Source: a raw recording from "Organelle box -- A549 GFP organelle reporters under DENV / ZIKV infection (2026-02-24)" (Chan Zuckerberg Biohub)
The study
Live A549 human lung adenocarcinoma cells, each well carrying one GFP-tagged organelle marker (MAP4, TOMM70, VPS35, ATG101, RAB11A or PEX3), were imaged in 3D every 6 h on a spinning-disk confocal, in two uninfected wells, one Dengue-infected and one Zika-infected. The collection allows organelles to be compared with and without infection.

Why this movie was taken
It is one uninfected control field (well A6) of the PEX3 set. Two grey panels show the same field. Left: GFP-PEX3, a peroxisome marker, as the archive's maximum projection, which may not span the whole cell depth; reduced in size, gamma 0.7, fixed contrast, brightest parts may saturate. Right: label-free phase, one plane, reconstructed from brightfield. Scale 0.352 µm per pixel. Only 4 frames, at 0, 6, 12 and 18 h after the first; no virus was added here. Cells can move, divide or detach unseen between frames. No correction for bleaching, drift or focus was added. The field was not chosen for what it shows, and fields of one well may overlap.

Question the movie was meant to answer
Without virus, how are the PEX3 signal and the cells arranged in this field, and what, if anything, changes over 18 h?

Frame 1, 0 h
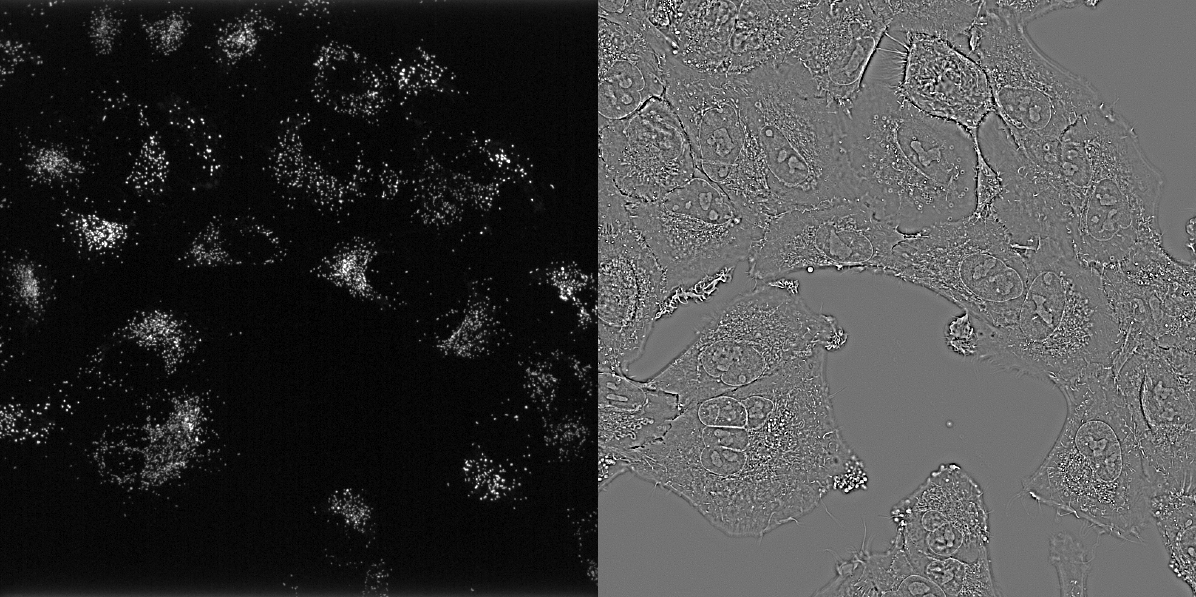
These A549 lung epithelial cells carry their peroxisomes as many separate small organelles, made visible by GFP-PEX3. PEX3 sits in the peroxisomal membrane, where it docks the carrier PEX19 so that new membrane proteins can be inserted. Peroxisomes oxidise very-long-chain fatty acids, make ether lipids and handle hydrogen peroxide. In other work they also host antiviral MAVS signalling, and Dengue and Zika capsid proteins both bind PEX19 and lower peroxisome abundance, although for Zika the loss does not need that binding (PMC8874546). This uninfected field therefore sets the baseline: how much peroxisome number, brightness and placement vary without virus.

At the start the cells form a spread, incomplete epithelial sheet, leaving about a quarter of the substrate open, with mostly flat bodies and clear nuclei and nucleoli. PEX3 marks discrete puncta, with little diffuse signal, so the tagged protein appears largely membrane-targeted. Peroxisomes gather beside or around most nuclei, leaving nuclear areas dark, and thin out towards the broad lamellae facing the gap. Such clustering probably reflects microtubule-based positioning and the thicker perinuclear cytoplasm. One compact, dark-edged cell in the upper sheet is the exception: it is held by retraction fibres and its puncta are scattered through the body, so it may be rounding up or not yet fully spread.

Cells already differ: some hold compact, bright clusters, others sparse, scattered puncta, probably through differences in expression, shape or depth captured. A large spread cell bordering the gap seems to contain four nuclei, flattened against each other, within one cell outline and one extensive peroxisome population.

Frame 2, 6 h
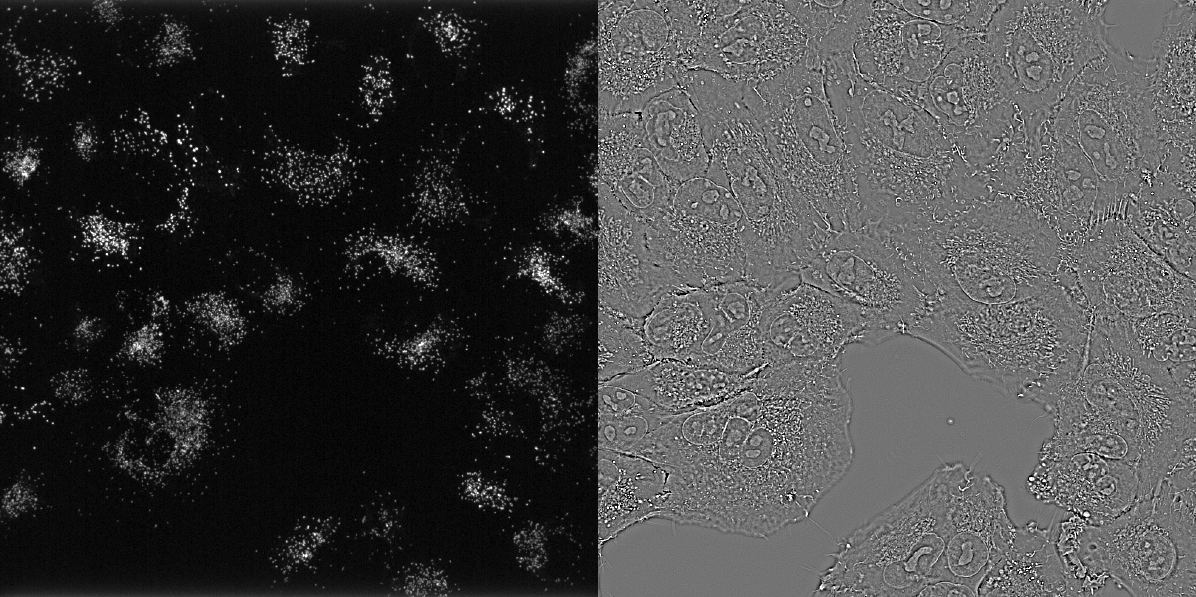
The epithelial sheet has spread and become denser, with open substrate falling from about 26% to 12% of the field. Most closure comes from the upper sheet, whose free edge has moved about 24 µm into the central gap, and from cells covering nearly all of the second gap beyond it. Cells now fill the slit above the large spread cell. The lower group has widened sideways and largely filled the channel beside it, but its tip has not advanced. More nuclei and separate PEX3 clusters occupy the field; immigration and division could both contribute, but no mitosis was captured. The ruffles seen at 0 h are gone while blebs and ruffles border other cells on the right side of the gap, so edge activity turns over within hours. The compact, dark-edged upper cell is no longer recognisable and flat cells occupy its place, consistent with flattening, division or departure.

Peroxisomes remain discrete and mostly juxtanuclear, with no general loss or shift to diffuse PEX3: detected puncta rise by about a quarter, slightly more than the cell-covered area. Their clusters have changed shape and position, probably as moving cells reorganise their microtubules and carry the organelles along. Differences between cells also persist: some still hold sparse, bright puncta, others many dim ones, suggesting partly stable differences in expression or peroxisome content.

The large cell keeps four closely grouped nuclei within one peroxisome population, strengthening the multinucleate reading.

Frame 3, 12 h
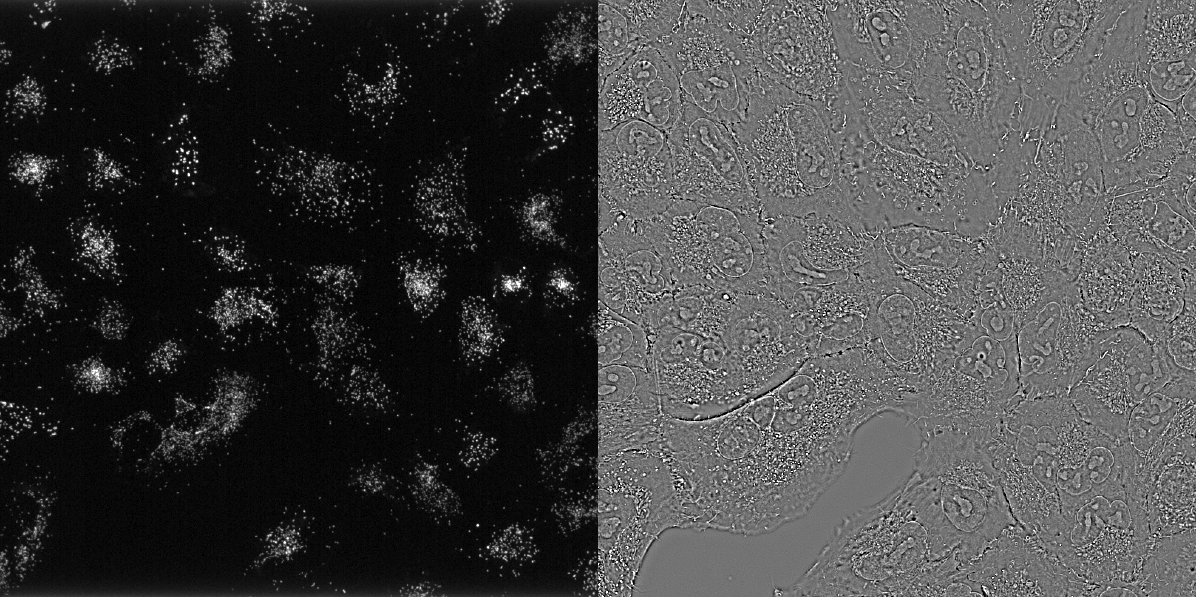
The epithelial sheet is closing over the substrate: cells from the upper and right sides have met the lower group, leaving only a cleft that covers about 5% of the field. Several new PEX3 clusters now lie where there was bare substrate or thin lamella, so advancing cells bring their peroxisomes with them. Cell crowding has increased, with migration and probably division both contributing.

Two adjacent small cells near the right edge hold similarly tight, bright clusters close to where one bright cluster lay at 6 h. Their summed PEX3 signals are almost equal, and together they come to about 94% of that earlier cluster, whereas clusters across the field differ widely. They are therefore probably sisters that halved one mother's peroxisomes; in other cultured mammalian cells peroxisomes gather at the spindle poles, which gives the daughters equal numbers (PMC2633614). No mitosis was seen, the brightest parts saturate, and both could still be neighbours.

The large multinucleate cell has become elongated along a sharp curved border with its neighbours, probably because crowding squeezes it against the gap. Its peroxisomes lie as a long band on the gap side of the nuclei and also run in thin lines between them, so the population is moulded around the nuclei as the cell is reshaped. Elsewhere PEX3 remains punctate, and a cell in the upper sheet still has few, bright puncta, supporting persistent cell-to-cell differences.

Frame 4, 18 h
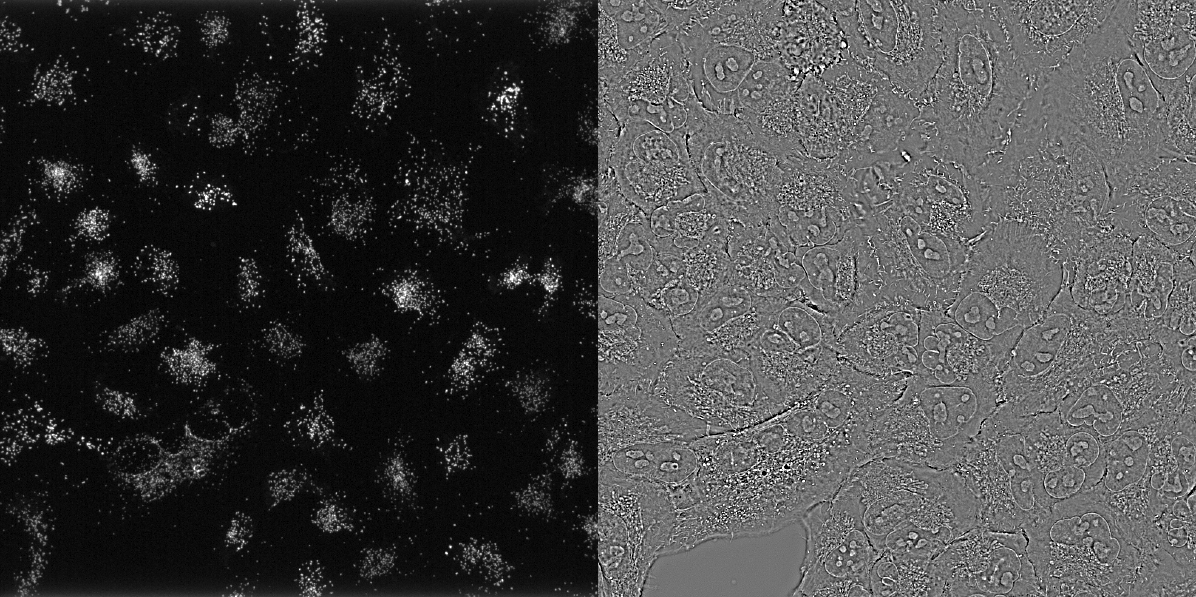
The epithelial sheet has almost closed: neighbouring cells have filled the tongue of open substrate, leaving a small pocket beneath the large cell, about 2% of the field. Cells are more tightly packed, and PEX3 clusters are more numerous. The spacing between neighbouring peroxisomes has hardly changed, so crowding adds clusters to the field without clearly packing the organelles more tightly. Division may add to the density, but no mitosis was captured. One raised, granular cell in the upper sheet has bright blebs at its border; it could be rounding up or dying.

The large cell is now a narrower strip: neighbours have encroached from above and from one side while its free edge has barely moved. Its four nuclei lie in a row near the upper border, and its peroxisomes, numerous and dim, lie mainly on the gap side and around rounded dark zones matching nuclei. In places they merge into lines along the nuclear edges, probably organelles too crowded to resolve, although some PEX3 in the nuclear envelope or ER cannot be excluded.

A cell with sparse, bright puncta, probably the one noted earlier, has shifted and drawn them together, and the bright, equal pair near the right edge persists. PEX3 remains largely punctate without general loss, so peroxisome position changes substantially with cell movement and crowding even without virus.

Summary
A549 cells carry peroxisomes as separate organelles, and PEX3 in the peroxisomal membrane helps insert new membrane proteins. At 0 h, mostly flat cells formed an incomplete sheet with about 26% of the substrate open, and PEX3 puncta gathered beside or around most nuclei and were sparse in the broad lamellae. By 6 h, the upper sheet had advanced about 24 µm, a second gap had nearly closed, and cells filled the slit above a large, apparently four-nucleated cell; 12% stayed open. By 12 h, the upper, right and lower groups had met, leaving a cleft of 5%. By 18 h, only a 2% pocket remained beneath the large cell. Migration and probably division increased crowding, but no mitosis was captured. Peroxisome clusters moved with the cells and became more numerous, without a clear change in the spacing of the organelles. In the large cell, the peroxisomes stayed moulded around its nuclei as it was squeezed into a strip. PEX3 remained largely punctate throughout.

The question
The movie answers it partly. All four frames show discrete, mainly juxtanuclear PEX3 puncta, with marked differences between cells in number, brightness and spread. Between 0 and 18 h the detected puncta rise by about 43% while the cell-covered area rises by about 33%, so puncta per covered area stay nearly constant (about 67 and 73 per 1000 µm²). The brightest puncta dim by up to a fifth, which bleaching, focus or expression could explain; a field from another uninfected well shows no such dimming. There is no general loss of puncta or shift to diffuse PEX3. Peroxisome number per cell remains unresolved: most cells cannot be followed securely across 6 h gaps, crowded organelles merge, and the projection may miss depth. One field cannot represent the well. Infected fields should be compared at matched cell density, since closure alone accompanies rearrangement.

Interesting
1. The large cell appears to hold four nuclei and many dim peroxisomes throughout. Peroxisome number may scale with cytoplasm or DNA content, with PEX3 spread over more organelles. Confidence is fairly high for multinucleation and low for scaling. Membrane and DNA labels with 3D counts per cell volume would test this.

2. Some cells hold few, bright puncta, including a probable single cell seen at several times. They may have more PEX3 per organelle, or clustered organelles that are not resolved. Reduced fission is less likely, because loss of DRP1 or MFF usually gives elongated peroxisomes (PMC9221819) and these look round. Confidence in the difference is high, but low for its cause. PMP70 and catalase staining, super-resolution imaging and PEX11β or DRP1 perturbation could separate these.

3. Two adjacent small cells hold bright, tight clusters of nearly equal PEX3 signal at 12 and 18 h, together about 94% of the one cluster there at 6 h. Sisters could have shared one mother's peroxisomes equally. Confidence in kinship is moderate, limited by saturation and the unseen division. Imaging every 5–10 minutes with a nuclear marker would establish lineage and measure partitioning.

